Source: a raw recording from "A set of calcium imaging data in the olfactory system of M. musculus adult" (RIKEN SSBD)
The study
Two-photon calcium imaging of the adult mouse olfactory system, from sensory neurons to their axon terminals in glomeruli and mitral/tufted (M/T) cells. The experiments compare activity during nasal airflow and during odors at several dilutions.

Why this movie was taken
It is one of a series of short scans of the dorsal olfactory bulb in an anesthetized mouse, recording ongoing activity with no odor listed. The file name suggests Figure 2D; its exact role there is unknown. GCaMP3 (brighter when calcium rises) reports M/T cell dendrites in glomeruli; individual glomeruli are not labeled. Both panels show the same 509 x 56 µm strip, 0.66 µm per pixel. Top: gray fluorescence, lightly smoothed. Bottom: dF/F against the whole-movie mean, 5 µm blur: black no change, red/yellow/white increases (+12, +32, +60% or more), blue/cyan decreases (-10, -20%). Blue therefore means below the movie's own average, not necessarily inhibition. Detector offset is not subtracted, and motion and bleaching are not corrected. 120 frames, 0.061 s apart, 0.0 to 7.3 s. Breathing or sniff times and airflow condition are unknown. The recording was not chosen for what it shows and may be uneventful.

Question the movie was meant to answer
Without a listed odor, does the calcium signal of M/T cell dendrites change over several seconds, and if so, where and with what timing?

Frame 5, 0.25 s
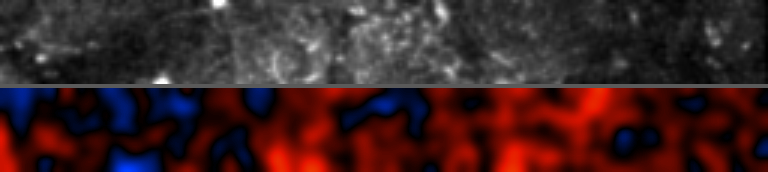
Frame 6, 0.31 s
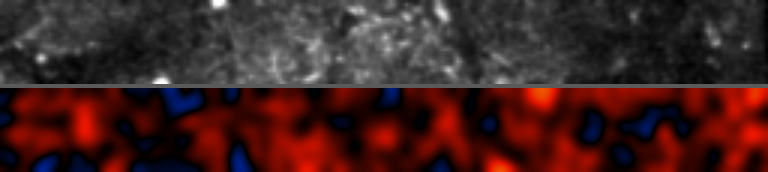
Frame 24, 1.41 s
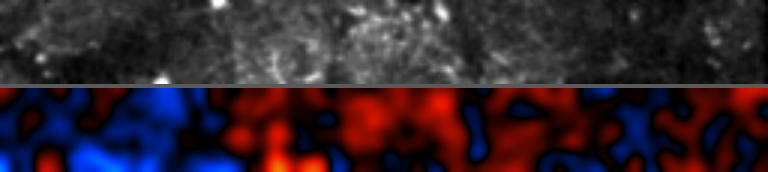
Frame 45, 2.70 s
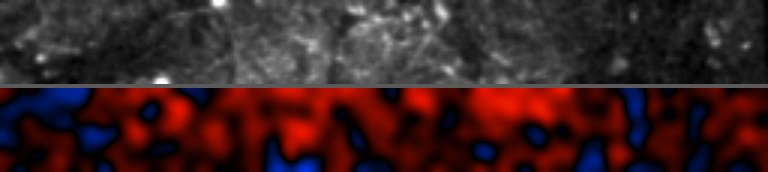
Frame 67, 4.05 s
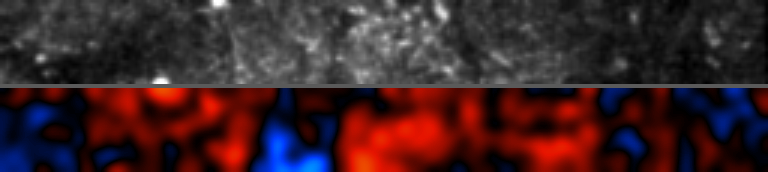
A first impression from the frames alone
The two slowly changing dendritic processes are nested in time: the curved one fades later and returns earlier. The notes treat the two processes as changing together, but the close-ups show an order. At 0.00-0.06 s the curved neighbour is already distinct while the branched process is weak. At 1.84-2.27 s the branched process has largely dissolved while the curved one is still clear. At 5.83 s the curved one is back while the branched one is not; the branched one is faint at 6.01 s and clear by 6.26-6.44 s. First on and last off suggests one slow variable crossed at two thresholds. That variable could be graded shared drive to dendrites of different excitability, with lasting calcium. It could equally be slow depth movement through a plane that holds the curved process longer. Independent dendritic events would not be expected to nest, so this constrains both explanations.

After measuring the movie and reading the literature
Two neighbouring dendrites brighten and dim almost together
In one recording, two fine nerve-cell branches in one smell-processing unit of a mouse brain dimmed and brightened together over several seconds; one seemed to fade later and return earlier mostly because it is brighter, and any true gap is about a seventh of a second and uncertain.

The tests that would separate calcium from focus, a red label and z-stacks, cannot be run here. There is one fall and one full rise in one movie, and the rise order alone is not significant under the stricter noise test (P 0.11-0.22).

Two thin processes in one glomerulus-like block are bright for about 1.6 s, dim until about 5.6 s, and bright again by about 6.8 s. The first reader saw an order: the curved one leaves later and returns earlier. After local background subtraction and scaling, the slow traces correlate at 0.99 in both ramps. Half-times are 2.04 and 2.18 s in the fall, 6.16 and 6.02 s in the rise. The sign holds for 12 of 12 mask and background variants, 4 of 4 gamma exponents and 7 of 7 fit windows. Under a common waveform both differences appear in 0-2 of 500 surrogates, and in 20 of 500 with the most conservative noise. A small real order is likely, not proven.

Most of the order seen by eye is brightness. The curved process has more signal above background (82 against 61 gray), so it stays above any visibility level longer. At 8 of 8 levels, giving the branched waveform the curved amplitude reproduces 52-81% of the fall gap and at least 79% of the rise gap, overshooting at the three lowest. Reading still frames at fixed contrast could thus have produced much of the nesting. The light smoothing cannot, since the processes lie about 10 pixels (20 µm) apart; gamma, saturation and breath sampling do not explain the residual.

A shared slow variable is supported for this pair. Two thresholds are not: both traces are graded, and at the foot of the rise the branched process is ahead. I had read the gap as varying along the curved process; that failed its noise test and is withdrawn.

Depth movement is unlikely but open. Texture beside the block is unchanged between bright and dim periods, and no outside pixel repeats a large rise. On the other side, one distant spot group partly follows the traces, and texture in the upper block matches slightly less well. That the processes belong to one tuft is inference.

Movie 18 has two neighbouring segments that rise together (r 0.96), too noisy to show an order. The nearest paper opened, PMC6597857, reports timing differences among sister tufted cell bodies; slow shared dendritic activity is reported in the accessory bulb. What is left as new is an uncertain 0.15 s order in one pair.

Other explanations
1. One shared drive with different static nonlinearity (the reader's graded excitability, or indicator saturation): about 12% as cause of the residual. For: curved minus branched is positive at mid-range in the initial rise, fall and final rise (+0.13, +0.15, +0.05). Against: at 10-30% of range the sign differs, +0.06 in the fall and -0.07 in the rise (2-9 frames per bin). Display saturation excluded: no process pixel at 250 gray or above.

2. Slow depth movement: about 10%. Not excluded: no red label or z-stack. For: one distant spot group (x 238) correlates 0.58-0.63 with the traces, though its level is +10% in the first bright period and -1% in the second; texture in the upper block is slightly less alike between bright and dim (0.964) than within bright (0.972). Against: texture right and left of the block is unchanged (0.989 against 0.988-0.990 within), lateral drift is about 0.1 pixel, and 0 pixels outside the block repeat a change above 25 gray. Another spot in the same block follows its own course (r 0.25-0.27).

3. Residual is noise or a small extra signal in the curved process (bump near 3 s, dip near 5.3 s): about 30%, overlapping the best explanation. For: single-ramp P 0.01-0.12 in the fall and 0.11-0.22 in the rise. Against: both signs together are rare.

4. Independent events: about 3%. Against: r 0.99 in both ramps.

5. Bleaching: excluded as cause, since both recover.

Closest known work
PMC6597857 (opened, passages), nearest: sister tufted cells of one glomerulus in anesthetized mice show different rise times and durations. Same: timing differences among output cells of one glomerulus. Differs: cell bodies, averaged odor inhalations. Left as new: only an uncertain 0.15 s order in one pair of dendritic processes during a spontaneous change lasting seconds.
PMC7244196 (opened, passages): synchronous infra-slow glomerular activity in the accessory bulb, including apical dendrites. Same: shared slow spontaneous dendritic calcium. Differs: accessory bulb, awake, no order between two processes in the passages read.
PMC3459005 (opened, passages): model of mitral tufts coupled in one glomerulus, citing correlated same-glomerulus pairs. Differs: model, millisecond scale.
PMC5890244 (abstract only): sister M/T cells with diverse odor timing. Differs: odor responses.
PMC3778317 (abstract only): stimulation changes spontaneous M/T activity for 2-35 s. Differs: no dendrite imaging.

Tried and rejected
Claim that the gap differs along the curved process: withdrawn. The three parts were chosen after seeing the data; their range (0.13 and 0.17 s) is within the noise null (P 0.22 and 0.18), although pairwise bootstraps had suggested it.
First null with dim-plateau noise only: too lenient, replaced.
First amplitude test quoted at one level (30 gray): replaced by 8 levels.
Lateral motion as cause: rejected (one of two methods under-recovered planted shifts, the gradient method did not).
Display saturation, gamma and breath sampling at 2.85 Hz as cause of the gap: rejected.
Same field in movies 18 and 72: no convincing match. Movie 18 holds a similar pair by eye but was not treated as the same glomerulus.
Movie 18 as replicate of the order: too imprecise; its fall fits hit a bound or nearly so.
A script error in a check was fixed in a check.

